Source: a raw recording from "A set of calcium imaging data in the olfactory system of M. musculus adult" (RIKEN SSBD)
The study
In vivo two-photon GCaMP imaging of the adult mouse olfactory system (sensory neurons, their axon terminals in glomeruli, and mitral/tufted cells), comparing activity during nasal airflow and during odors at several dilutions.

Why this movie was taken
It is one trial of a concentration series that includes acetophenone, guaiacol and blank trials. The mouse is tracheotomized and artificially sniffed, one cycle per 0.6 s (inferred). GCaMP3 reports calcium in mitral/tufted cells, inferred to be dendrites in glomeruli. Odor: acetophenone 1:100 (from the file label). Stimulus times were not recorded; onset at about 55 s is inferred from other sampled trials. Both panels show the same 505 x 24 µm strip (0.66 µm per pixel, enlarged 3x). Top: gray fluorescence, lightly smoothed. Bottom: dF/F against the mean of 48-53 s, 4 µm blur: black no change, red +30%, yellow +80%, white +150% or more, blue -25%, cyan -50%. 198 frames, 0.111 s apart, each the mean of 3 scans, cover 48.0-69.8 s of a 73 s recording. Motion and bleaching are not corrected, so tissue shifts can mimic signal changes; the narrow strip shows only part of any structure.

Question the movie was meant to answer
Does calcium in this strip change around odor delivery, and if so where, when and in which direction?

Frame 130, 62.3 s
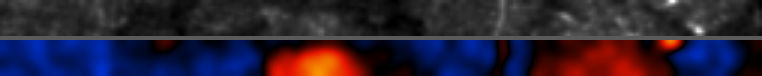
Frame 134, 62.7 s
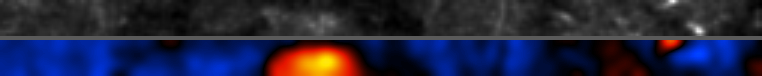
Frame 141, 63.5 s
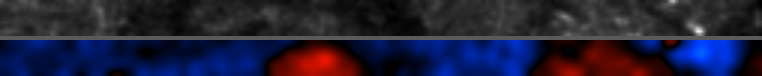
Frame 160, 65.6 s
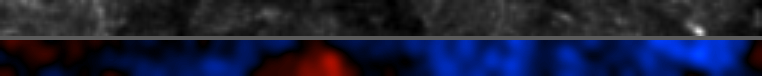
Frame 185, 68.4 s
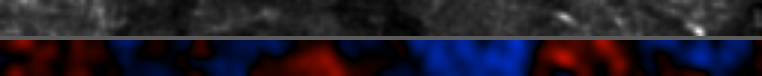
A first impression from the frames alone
After odor, two dendrite groups that cycled together before it drift into opposite sniff phase, with no return by the end. Before odor the two groups peak within about 0.04 s of each other. Afterwards the lead of the group beside the bright compact structure grows: about 0.14 s at 63 s, 0.2 s at 65 s and nearly 0.3 s by 68.4-69.8 s. At 69.4 s one is about 20% raised while the other is 6-8% low, and they swap at 69.6 s. The far-end keeps its pre-odor phase, so the other group has moved. Airflow-driven mitral/tufted rhythms are known to shift phase during odor. Here the shift keeps growing for seconds after most excitation has ended, so it could be a short memory of the odor held as timing. Rebound drive, altered inhibition, residual odor, or loss of one of two mixed rhythmic inputs could each cause it.

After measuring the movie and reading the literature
Strong odor leaves one patch sniffing in reverse
In the one trial available at the strongest acetophenone dose (1:100), a patch of olfactory-bulb dendrites that brightened in step with a neighboring glomerulus before odor brightened when it dimmed in 8 of 8 late sniffs, which did not happen in any of four other trials.

Each artificial sniff makes calcium in most of this strip rise and fall even without odor. The first reader saw that after acetophenone 1:100 two dendrite groups that had moved together came to alternate. The pixels confirm it in this one trial: D, beside the bright compact structure, matches the far-end glomerulus in 10 of 10 pre-odor sniffs and opposes it in 8 of 8 late sniffs. None of the four other movies shows it.

No repeat at this dose, airflow trace or recording of inhibition was available, so the effect is one case and its cause is untested.

The sniff clock holds at 1.667 Hz in all five movies. Far-end keeps its phase within 0.02 s, while D moves from +0.10 s to -0.23 s. The change fills one sharply bounded patch. Motion is tiny and similar in every movie, a neighboring region is silent, and simulated scan averaging with a fixed phase never gives such a lag.

'Growing phase drift' should be reworded. D's rhythm passes through an amplitude minimum and follows a nearly straight path in the complex plane, as expected when one rhythm fades while an opposite one grows. The drift models tried fit less well. The starting phase is the advance already present during odor; the ending phase is close to D's own airflow rhythm inverted, 1.7 times its former size.

Dose matters. After acetophenone 1:2700 and 1:8100, D's rhythm nearly vanishes at about -30% calcium, without reversal; blank and guaiacol keep normal phase.

My preferred explanation, inferred, is that D lost its own sniff-locked drive and then regained tonic activity, exposing inhibition from airflow-driven neighbors. D's amplitude follows its tonic level (r = 0.91), but three measurements count against a simple version: guaiacol raises D's tone by 38% with normal phase, reversal starts while D's mean is still below baseline, and the mid region does not follow tone. The late waveform does not separate a dip from a peak. Late anti-phase excitation, for example from leftover odor, stays a close rival, weakened by growth over several seconds and by a silent odor-driven neighbor.

The nearest paper I opened, PMC6597857, reports clean-air suppression in mitral/tufted cells, visible only when ongoing activity is high. What is left as new is the reversal of an air-excited patch after a strong odor. The likely source paper could not be opened, so its Fig 6 or S6 may already plot this. Later-numbered trials start at normal phase, which suggests recovery (order inferred).

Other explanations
1. Late anti-phase excitation, from leftover odor (slow washout or odor moved by the opposite airflow phase) or rebound. For: strongest dose only; D re-brightens to +23% and mid stays near +20%; the late waveform rises as far as it dips (+0.20/-0.18), so it does not favor a dip over a peak. Against: the rhythm grows for 7 s after odor; thinL, strongly odor-driven, stays at -24% without rhythm. About 0.33.

2. Two mixed cell components (for example tufted and mitral) with different phases, one silenced. For: such differences are established. Against: phase is uniform across sub-columns and rows, though neuropil can hide mixing. About 0.13.

3. Gradual timing drift held as odor memory. For: phase angle moves steadily; no return by file end. Against: the drift models tried fit worse; amplitude passes through a minimum. About 0.07.

4. Own breathing near 1.71 Hz, or motion. For: free-frequency peak in D is 1.7125-1.715 Hz; image shifts do peak near the sniff frequency. Against: free frequency fits worse; lateral shifts are about 0.04 displayed pixel and similar elsewhere; thinL shows none. About 0.04.

5. Averaging, projection or display. A simulation of 3-scan averaging and 0.11 s sampling with fixed phase, noise and rising baseline gives lags of -0.077 to +0.009 s in 500 runs, never +0.28. No duplicate frames; 0.03% saturated; unchanged after subtracting thinL. About 0.03.

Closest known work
Nearest opened: PMC6597857 (Short and Wachowiak 2019; passages). Same: artificial inhalation, two-photon GCaMP6f in mitral/tufted cells, phasic suppression at each inhalation, in clean air too, visible only when ongoing activity is high. Differs: sparse suppressed cells. Left as new: a whole patch that was air-excited and reverses after a strong odor.

PMC7378796 (passages): sniff-locking in receptor and projection neurons; no post-odor reversal in what I read.
PMC3432043 (passages): respiratory membrane oscillations in mitral/tufted cells depend on excitability under current injection; rat, intracellular, not post-odor.
PMC4585128 (passages): 30 s odor lowers later glomerular responses for minutes by peripheral adaptation; no phase.
PMC8059884 (passages): some glutamate signals return slowly after odor; no reversal in the passages.
PMC8369031 (review, passages): preferred phase shifts with inhalation frequency; sniff rate is fixed here.
PMC10957668 (review, passage): mitral and tufted cells fire at different respiratory phases.
PMC3027679 and PMC10904487: keyword search inside, no match.
PMC3761593 (Patterson 2013, odor afterimage): not in the open collection; title only.

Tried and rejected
Free frequency, constant- and variable-amplitude drift, one fixed phase (all fit worse); motion by image registration (small, similar in all movies); duplicate frames (none); neuropil haze; two sub-patches (uniform phase); scan averaging and sampling (simulated); detrending choice.

Narrowed after checking: 'raised tonic activity reveals the reversal' is not sufficient, since guaiacol raises D by 38% without reversal. 'Mid also reverses' is withdrawn, since mid had little rhythm before odor. 'No return by the end' holds inside this file; later-numbered trials (15, 16, 17, 22) start with D at its usual phase, with trial order inferred from file numbers.

